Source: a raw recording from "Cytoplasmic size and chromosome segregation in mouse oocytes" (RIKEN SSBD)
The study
The authors artificially halve or double the cytoplasm of mouse oocytes, film them alongside controls, and test whether cytoplasmic size affects the acentrosomal spindle, chromosome alignment and anaphase entry in meiosis I.

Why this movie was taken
It is one of many live recordings made to compare oocytes of different cytoplasmic size. Whether this oocyte was halved, doubled or a control was not recorded, nor was the stage at the first frame. Left: confocal fluorescence, a maximum projection of 11 planes 4 µm apart, so depth is lost. Green (EGFP) is probably spindle microtubules and magenta (mCherry) probably chromosomes; both are inferred. Right: transmitted light, middle plane only. Each panel is 53 µm wide (0.119 µm per pixel). 161 frames, about 5.17 min apart, 0 to 826.9 min; 34 are missing and black. Whole-field jumps are probably microscope re-centring. Images are smoothed, with fixed contrast per channel, so a weak channel may show mostly background; bleaching is uncorrected. The recording was not selected for its content and may be uneventful.

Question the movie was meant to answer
How do the spindle and chromosomes behave over time in this oocyte, and do the chromosomes segregate, and if so when and how?

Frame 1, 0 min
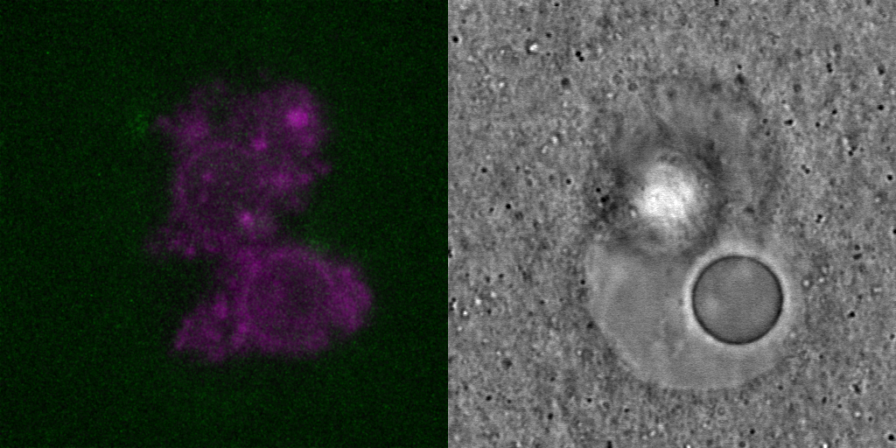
This is a fully grown mouse oocyte, whose cytoplasm normally fills a cell about 80 µm wide and so overflows this field. Such oocytes wait in prophase I with their chromosomes inside a large nucleus, the germinal vesicle. From other work, Cdk1 activation breaks this nucleus down. Multiple acentriolar microtubule-organizing centres and chromosome-driven nucleation then build a spindle without centrosomes, the bivalents align, and APC/C activation triggers anaphase and polar body extrusion. The study asks how cytoplasmic volume alters this sequence, since a larger cell may dilute checkpoint signals made at kinetochores and loosen spindle-pole organization.

The oocyte is still at the germinal vesicle stage. Organelle-poor nucleoplasm, roughly 25 µm across, encloses a sharp-edged nucleolus about 11 µm wide, and the mCherry signal, probably chromatin, is spread around it with brighter foci that may be chromocentres. A second chromatin territory lies against the first, around another, out-of-focus nucleolus-like body. Two adjoining nuclei would fit two fused oocytes, hence doubled cytoplasm, but overlapping cells or a lobed nucleus remain possible. EGFP is nearly uniform, so no spindle has formed; faint patches beside the nuclei could be microtubule-organizing centres.

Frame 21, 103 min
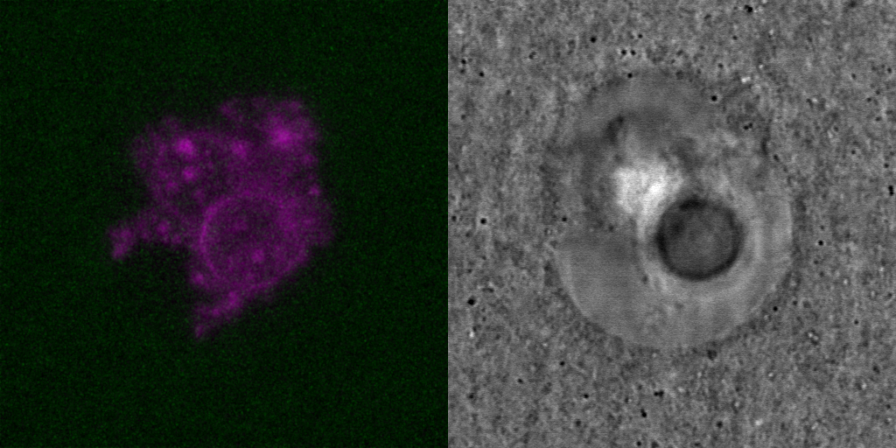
The oocyte remains in prophase I, but its probable microtubule-organizing centres are already being remodelled on the nuclear surface. At 31 minutes about four EGFP patches sit at the border of and between the two chromatin territories. By 47–67 minutes they have drawn out into a strip across the nuclei, and by 103 they have dispersed into the background. In other mouse oocytes, PLK1 decondenses these centres and dynein stretches them into ribbons along the nuclear envelope before it breaks down (PMC4501430), which fits this sequence. No spindle-like array has formed.

Organelle-poor nucleoplasm still excludes the granular cytoplasm and both nucleolus-like bodies persist, so Cdk1 has presumably not passed the threshold for disassembling the lamina and nucleoli. The two bodies shift back and forth and now partly overlap in view, while the joint nuclear outline has shortened from about 38 to 33 µm. Actin- and microtubule-driven stirring, known from other prophase oocytes, could jostle them, but rotation in depth would look similar, so fusion is not shown. The probable chromatin rims the nucleoli, consistent with the "surrounded nucleolus" state of meiotically competent, transcriptionally quiet oocytes. It has not condensed into separate bivalents.

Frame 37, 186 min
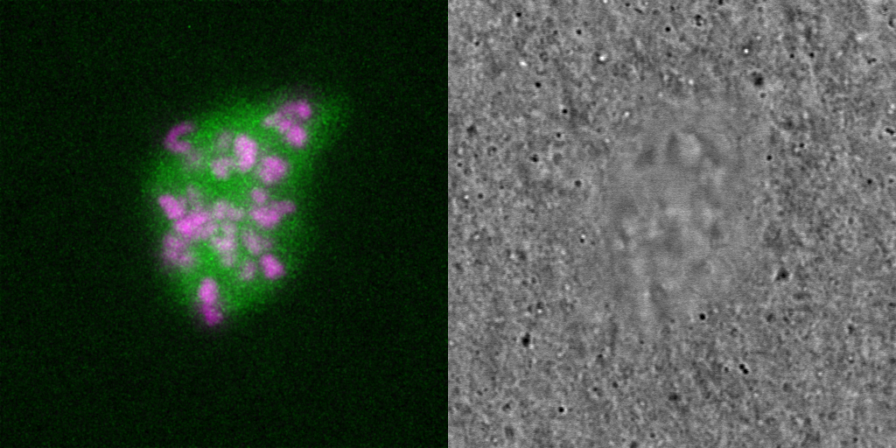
The oocyte has resumed meiosis and entered prometaphase I. The germinal vesicle broke down between 129 and 140 minutes: both nucleolus-like bodies and most of the nuclear border are gone by 140, and the last clear zone by 145, consistent with switch-like Cdk1 activation. Chromatin that still ringed both nucleoli at 129 minutes condensed and drew together from about 27 to 21 µm across. It then resolved into compact, probably bivalent chromosomes.

Microtubules assemble around them within minutes: a faint EGFP streak lies among the chromatin at 140 minutes, strengthens at 145, fills the chromosome cloud patchily by 155 and becomes a continuous mass about 28 µm long by 186. Growth beside the chromosomes fits RanGTP-driven nucleation plus organizing-centre activity, though no discrete centres are resolved. As the mass expands, chromosomes spread through it and out to its edges, probably carried by microtubule growth and motors. It tapers toward one corner but has no clear bipolar axis, and nothing is aligned.

Both chromatin territories entered one array, so overlapping cells are now unlikely. Fused oocytes or one lobed nucleus remain possible, because overlap prevents a reliable chromosome count.

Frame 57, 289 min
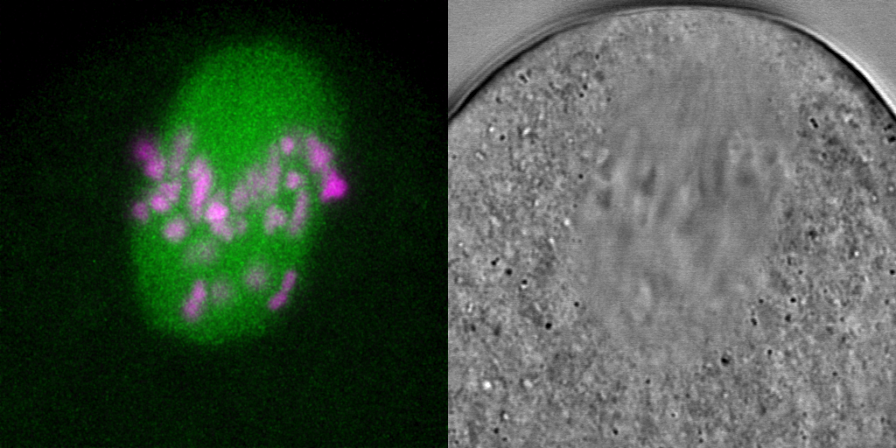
The oocyte has built a bipolar spindle and is moving it to the cortex while still gathering its chromosomes. From 202 to 238 minutes chromosomes lie mostly over the surface of an ellipsoidal microtubule array, consistent with microtubules pushing them outward. From 253 minutes many lengthen along the spindle axis, probably bivalents stretched by attachment to opposite poles. By 289 minutes the spindle is about 37 µm long, with broad, unfocused poles; most chromosomes form a ragged band about 11 µm deep, but several remain toward the inner pole, so this is late prometaphase.

Its leading pole ends about 5 µm from the cortex at 289 minutes. It probably came closer from about 10 µm at 253, although the nearest cortex then lay outside the field. In other mouse oocytes, formin-2-nucleated actin drives such migration, which positions the first polar-body division.

About 30–37 chromosome bodies at 202–222 minutes exceed the usual 20 bivalents, although lobes could inflate the count. The same counting finds only about 12–19 in three other oocytes of this study, and the chromosomes here cover roughly twice their area, which together favour two chromosome sets. The overlying cortex curves like a circle about 65 µm across, but one cap of a deformable cell says little about cytoplasmic volume.

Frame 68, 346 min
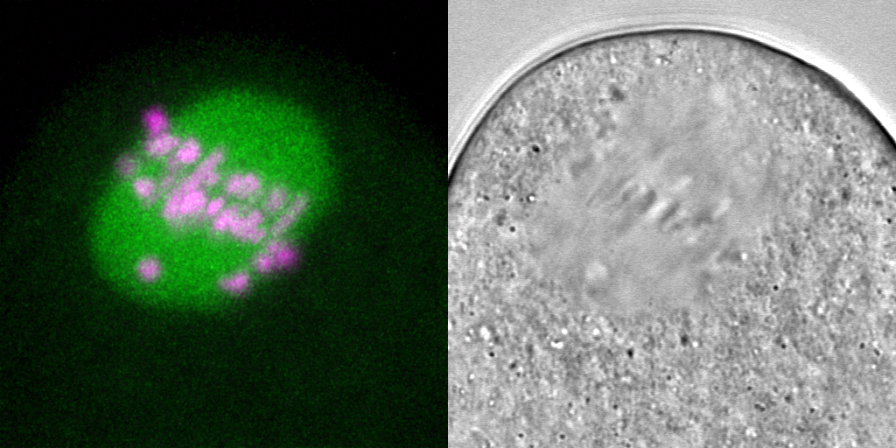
The oocyte congresses most of its chromosomes but does not enter anaphase. The ragged band narrows from about 11 to 8 µm, with many chromosomes still stretched along the spindle axis, as expected for bivalents under tension from opposite poles. Alignment is uneven: at 336 minutes a thread about 11 µm long reaches from the plate toward the inner pole, and by 346 only separate bodies lie along that path. This could be an overstretched bivalent or several chromosomes overlapping, so premature separation is not shown.

The spindle shortens from about 37 to 31 µm in projection, perhaps partly by tilting, and keeps broad poles. It turns obliquely to the cortex, with its leading pole now about 7 µm away, so the earlier approach has not held.

Individual bivalents probably remain stranded near the poles. At 310–315 minutes a round body lies near the leading pole and another toward the inner pole; by 336 the first is gone, presumably congressed, while one persists near the inner pole. These round bodies appear as rings about 3 µm wide in transmitted light and carry about as much mCherry as chromosomes lying free earlier, so they are more likely whole unaligned bivalents than debris.

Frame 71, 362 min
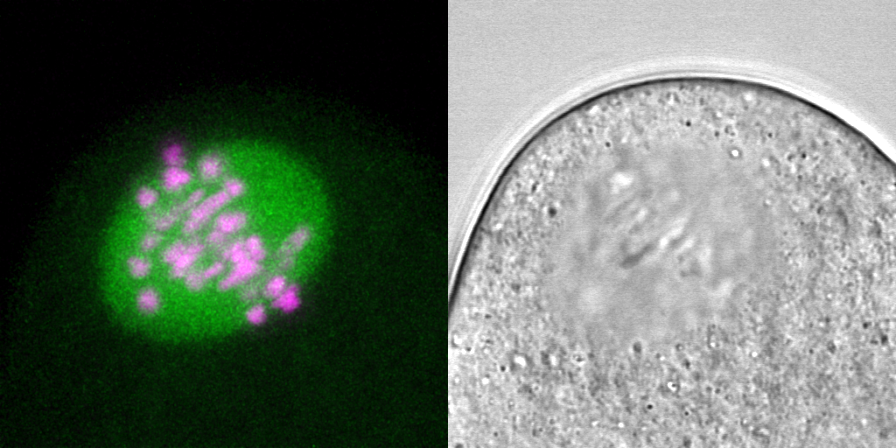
The oocyte has lost some of its earlier alignment and remains in prometaphase. Chromosomes spread along the spindle axis, most clearly by 357 minutes, broadening the band from about 8 to 11 µm. Many are now separate rods parallel to the axis, some 7–9 µm long, as expected for bivalents pulled toward opposite poles, while rounder bodies lie toward the inner pole. They have not sorted into two receding groups, so this is not anaphase. Unstable attachments, with chromosomes oscillating or being reoriented, would probably loosen the band, but a tilting spindle would also broaden it in projection.

The spindle stays broad-poled and about 30 µm long, and gets no closer to the cortex (about 7–8 µm). Chromosomes at the rim of the band still lie outside the microtubule mass.

The lone, probably bivalent body near the inner pole persists without joining the band, so at least one chromosome has stayed poleward for about half an hour. By 362 minutes another body lies within about 4 µm of it, on the band's inner side, which suggests that further chromosomes are slipping poleward.

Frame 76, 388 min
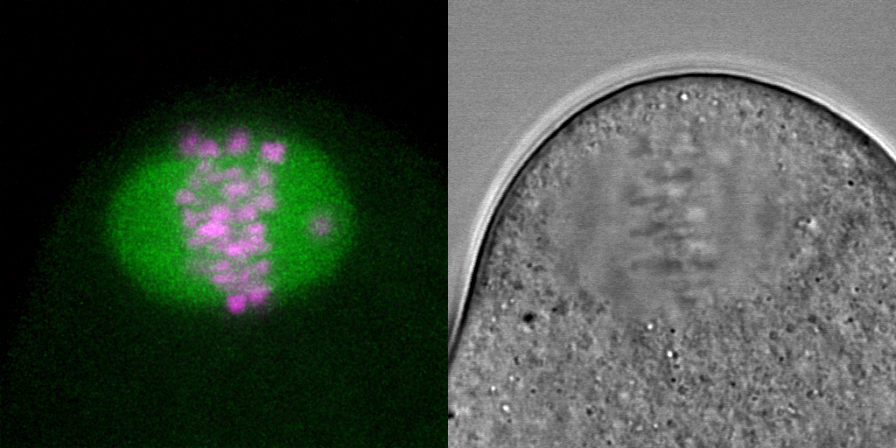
The oocyte regathers most of its chromosomes while its spindle turns, and it remains in late prometaphase. The chromosomes stay loosely spread until about 382 minutes, then draw into a band about 9 µm deep by 388. Most lie as short rods along the spindle axis, some with paired ends, as expected for bivalents pulled toward opposite poles. No gap opens between receding sets, so anaphase is not shown.

Straggling bodies on the inner-pole side become indistinguishable from the band's edge, probably by congressing. At the other end, a separate body appears by 377 minutes and lies about 6 µm beyond the band by 388. It is probably an unaligned chromosome drawn poleward, although its dimness may mean it lies near the edge of the imaged depth.

The spindle, still about 29 µm long and broad-poled, rotates roughly 25°. Its axis now runs roughly along the nearest cortex rather than pointing a pole into it, which would not favour compact polar-body division. Meanwhile the cortex over it becomes more tightly curved, from a fitted circle about 61 to 55 µm across. Imbalanced actin forces could turn the spindle, but the changing outline means whole-oocyte rolling or reshaping is not excluded.

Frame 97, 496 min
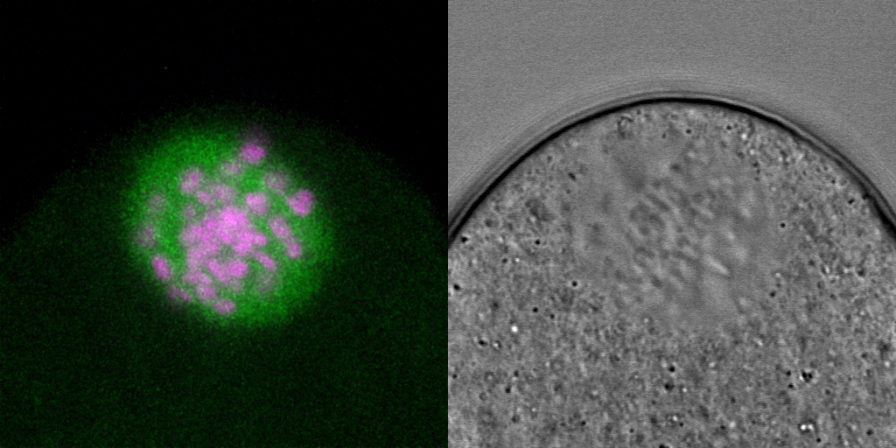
The oocyte reaches its tightest alignment so far without visible anaphase, and its spindle then turns toward an end-on view. Between 388 and 424 minutes the spindle axis swings by roughly 40° and again points one broad pole obliquely at the cortex. From about 439 to 470 minutes most chromosomes lie in a band only about 8 µm deep, as expected when most bivalents have reached balanced attachment. From 481 minutes the spindle probably tilts into depth: the microtubule array shortens from about 29 to 26 µm, by 21 µm wide, and the band opens into a disc about 18 µm wide, close to its former length. Many rods now look like dots, as expected along their stretch axis, so tilt explains most of the apparent scatter, although some misalignment could be hidden. The cortical gap narrows from about 5 to 3 µm in projection; actin forces or whole-oocyte rolling could do this.

Alignment was still incomplete: at 424 and 460 minutes a few chromosomes lie off the band toward the cortex-facing pole. The lone body at the other pole stays poleward to 424 but is indistinguishable by 434, having congressed or been projected over the plate. More than 20 bodies are discernible around and within the central cluster, again favouring two chromosome sets.

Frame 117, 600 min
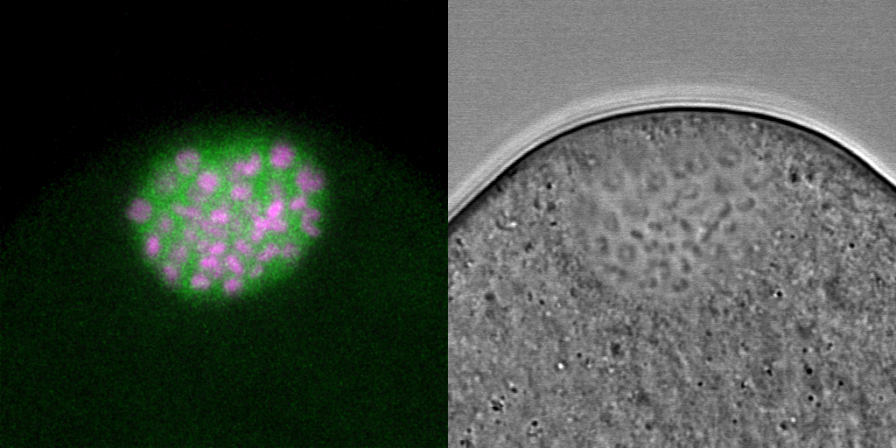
The oocyte is still holding in meiosis I, nearly 8 hours after nuclear breakdown, with its spindle turning in depth. The spindle swings back to near side view by 532–548 minutes: microtubules extend beyond both sides of a ragged band of axial rods, which fits bivalents still pulled toward opposite poles. By 563 minutes it probably faces us nearly end-on, and the chromosomes fill an oval about 23 by 18 µm through 600 minutes. This orientation change, rather than plate collapse, probably explains the apparent scatter.

Roughly 30 or more bodies are now separable. Many share one transmitted-light plane, which favours two chromosome sets in one plate over two separated anaphase discs, although univalents are not excluded. Ring-shaped bodies near the rim are probably bivalents seen along their axis. Microtubules fill the spaces between chromosomes, and no polar body is visible, but segregation along depth would be hard to see.

The cortex over the spindle flattens, from a fitted circle about 63 to 71 µm across, so this curvature reflects local cell shape or tilt more than cytoplasmic volume.

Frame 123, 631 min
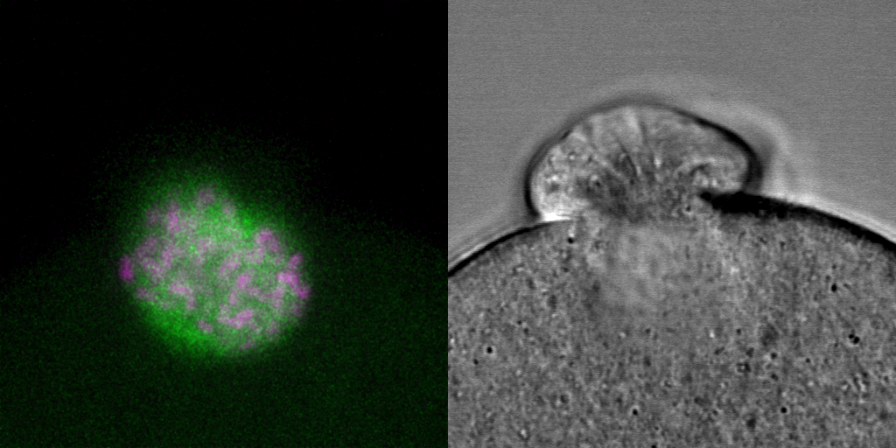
The oocyte has entered anaphase I and is starting an asymmetric division, about 8 hours after nuclear breakdown. Through 620 minutes thick, probably bivalent bodies persist in the near end-on array. By 625 minutes they give way to smaller, dimmer, more numerous pieces, as expected when APC/C activates separase and arm cohesion is lost. Whether any chromosome was still off the plate cannot be judged end-on; in other mouse oocytes a few misaligned bivalents do not block anaphase I (PMC3898714).

The cortex over the spindle lifts at the same time, then balloons by 631 minutes into a folded protrusion about 28 µm wide and 13 µm high. In other mouse oocytes, falling Cdk1 activity triggers formin-driven F-actin that pushes the anaphase spindle into the cortex and makes it protrude (PMC6168559). That and cortical actomyosin contraction could explain so fast an outpocketing, though neither is labelled here. The protrusion still joins the oocyte by a broad neck, so cytokinesis is incomplete.

Chromosomes now form two offset, overlapping groups, with EGFP brightest in the notches between them, perhaps central-spindle microtubules. This suggests separating sets seen obliquely. Most mCherry remains beneath or near the neck, so delivery of one set into the protrusion, and accurate segregation, are not yet shown.

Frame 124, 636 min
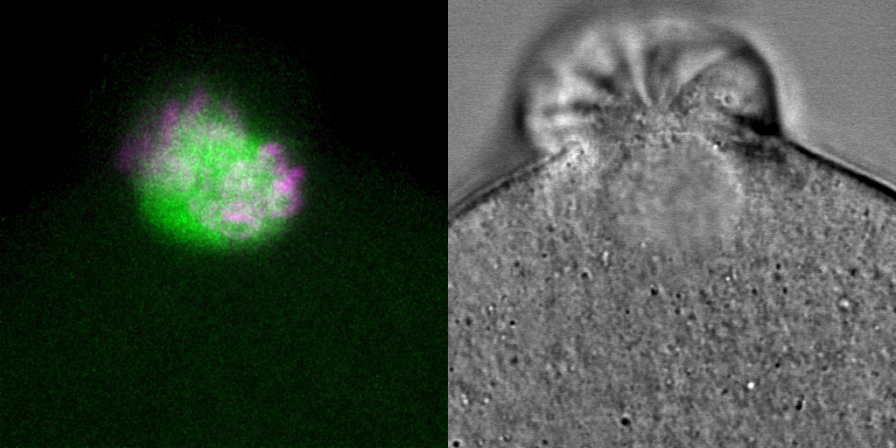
The oocyte is continuing anaphase I and carrying one chromosome set into the forming polar body. Relative to the neck, the spindle and chromosomes move outward by about 3–4 µm. The outer, dimmer set now straddles the neck, with its leading chromosomes overlying the protrusion, while the brighter set lies over a clear, organelle-poor zone about 15 µm wide just inside the oocyte. This strengthens the reading of two separating sets, although overlap in projection does not prove delivery. The sets are only about 9–10 µm apart in projection, hardly changed, so further separation is probably along depth.

Within each set, individual bodies blur together, probably clustering toward a pole. EGFP strengthens between the sets, especially in the notches, consistent with central-spindle microtubules that would direct the cleavage ring.

The protrusion swells to roughly 31 by 16 µm, still deeply folded, and the adjoining cortex straightens into slopes leading to the neck. Continuing actomyosin contraction would explain this, but the neck remains broad and cytokinesis is incomplete.

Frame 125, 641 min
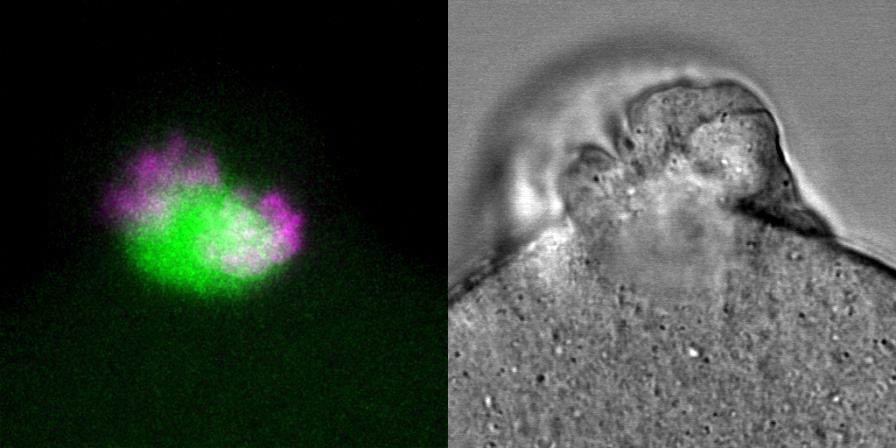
The oocyte is separating its chromosomes in anaphase I, and a chromosome-poor, EGFP-rich zone now opens between the two sets. Their projected separation grows slightly, from about 9 to 12 µm, and EGFP recedes from their outer faces. This fits chromosomes moving poleward while microtubules bundle into a central spindle, although tilt could contribute. No lagging chromosome stands out, but overlap could hide one.

The outward push of the spindle has largely paused: relative to the oocyte flanks it moves by only about 1 µm. Most of the dimmer set nevertheless overlies the protrusion, beyond the neck, while the brighter set stays just inside the oocyte, next to the organelle-poor zone. Delivery into the polar body is therefore better supported, though not proven in projection.

The protrusion reorganizes into granular lobes under a blurred dome, altogether about 35 by 22 µm, so much of it lies outside the middle plane. Cytoplasm is probably being forced in by cortical contraction. The neck narrows at most modestly, from about 25 to 20 µm, so cytokinesis remains incomplete.

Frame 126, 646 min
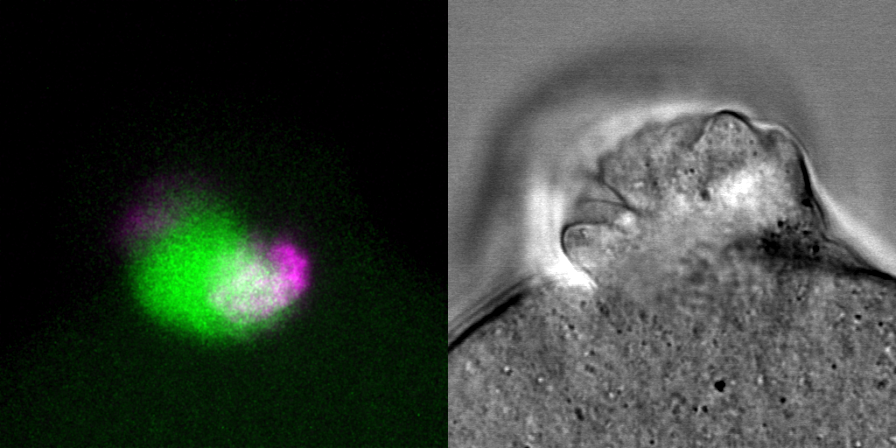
The oocyte is elongating its anaphase spindle and driving the two chromosome sets further apart. Their projected separation grows from about 12 to 15–16 µm, and a broad EGFP-rich zone, with little mCherry, now fills the gap. This strengthens the case for a central spindle, whose antiparallel microtubules probably slide apart as in anaphase B.

Movement is one-sided: relative to the neck, the brighter set barely shifts and stays just inside the oocyte, while the outer set travels roughly 4 µm further over the protrusion. The outer set also dims sharply. It is probably leaving the imaged depth with the out-of-plane polar body, rather than losing chromatin, though this hides any stragglers there.

One flank of the neck has sharpened into a notch beside the EGFP-rich zone, consistent with furrowing near the central spindle. The other flank is unclear and the neck remains about 18–20 µm wide, so cytokinesis is incomplete.

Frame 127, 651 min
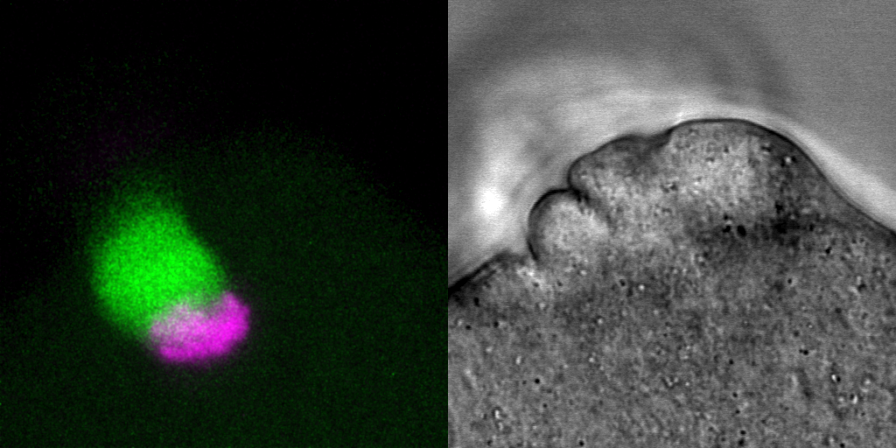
The oocyte is in late anaphase I, elongating its spindle and driving the retained chromosomes deeper inside. The inner set compacts into a crescent about 12 µm wide, capping the spindle with little EGFP beyond it, as expected when chromosomes reach a pole and the remaining microtubules form a central spindle. No lagging chromosome stands out in the visible EGFP-rich zone.

Unlike the earlier one-sided movement, the inner set now travels roughly 6 µm inward relative to nearby cortical landmarks. The spindle axis swings by roughly 35–40°, closer to perpendicular to the cortex, probably through central-spindle sliding plus cortical flow or whole-cell rolling. Only a trace of the outer set remains, about 24 µm away, so its delivery and any stragglers there cannot be checked.

The protrusion looks lower and broader, merging smoothly with the oocyte on one side. Partial relaxation or a changed optical plane could explain this. The earlier notch therefore does not establish a closing furrow, and cytokinesis remains incomplete.

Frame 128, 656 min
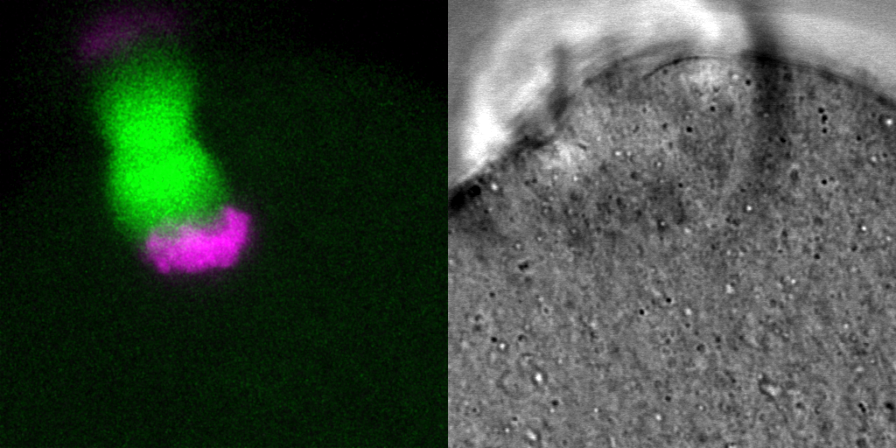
The oocyte is in late anaphase I, and its two chromosome sets now sit at opposite ends of one EGFP-rich spindle. The outer set reappears as a dim, roughly 12 µm wide band, so its earlier fading was due to leaving the imaged depth, as suspected, not to chromatin loss. The sets lie about 25–26 µm apart, little more than the previous estimate of 24 µm, so elongation is probably slowing. No chromosome lags visibly between them, although faint or out-of-depth stragglers remain possible.

EGFP brightens in the middle of the spindle, and the array gains a shallow waist about 10 µm wide between broader ends. Antiparallel bundling by proteins such as PRC1, with early squeezing by a contractile ring, would explain this, but better alignment with the imaged slices would also raise brightness.

The folded lobes disappear from the middle plane, leaving a smoother cortex beneath a blurred dome. The outer set projects about 6 µm beyond this cortex, which supports delivery into an out-of-plane polar body. No closed furrow is visible.

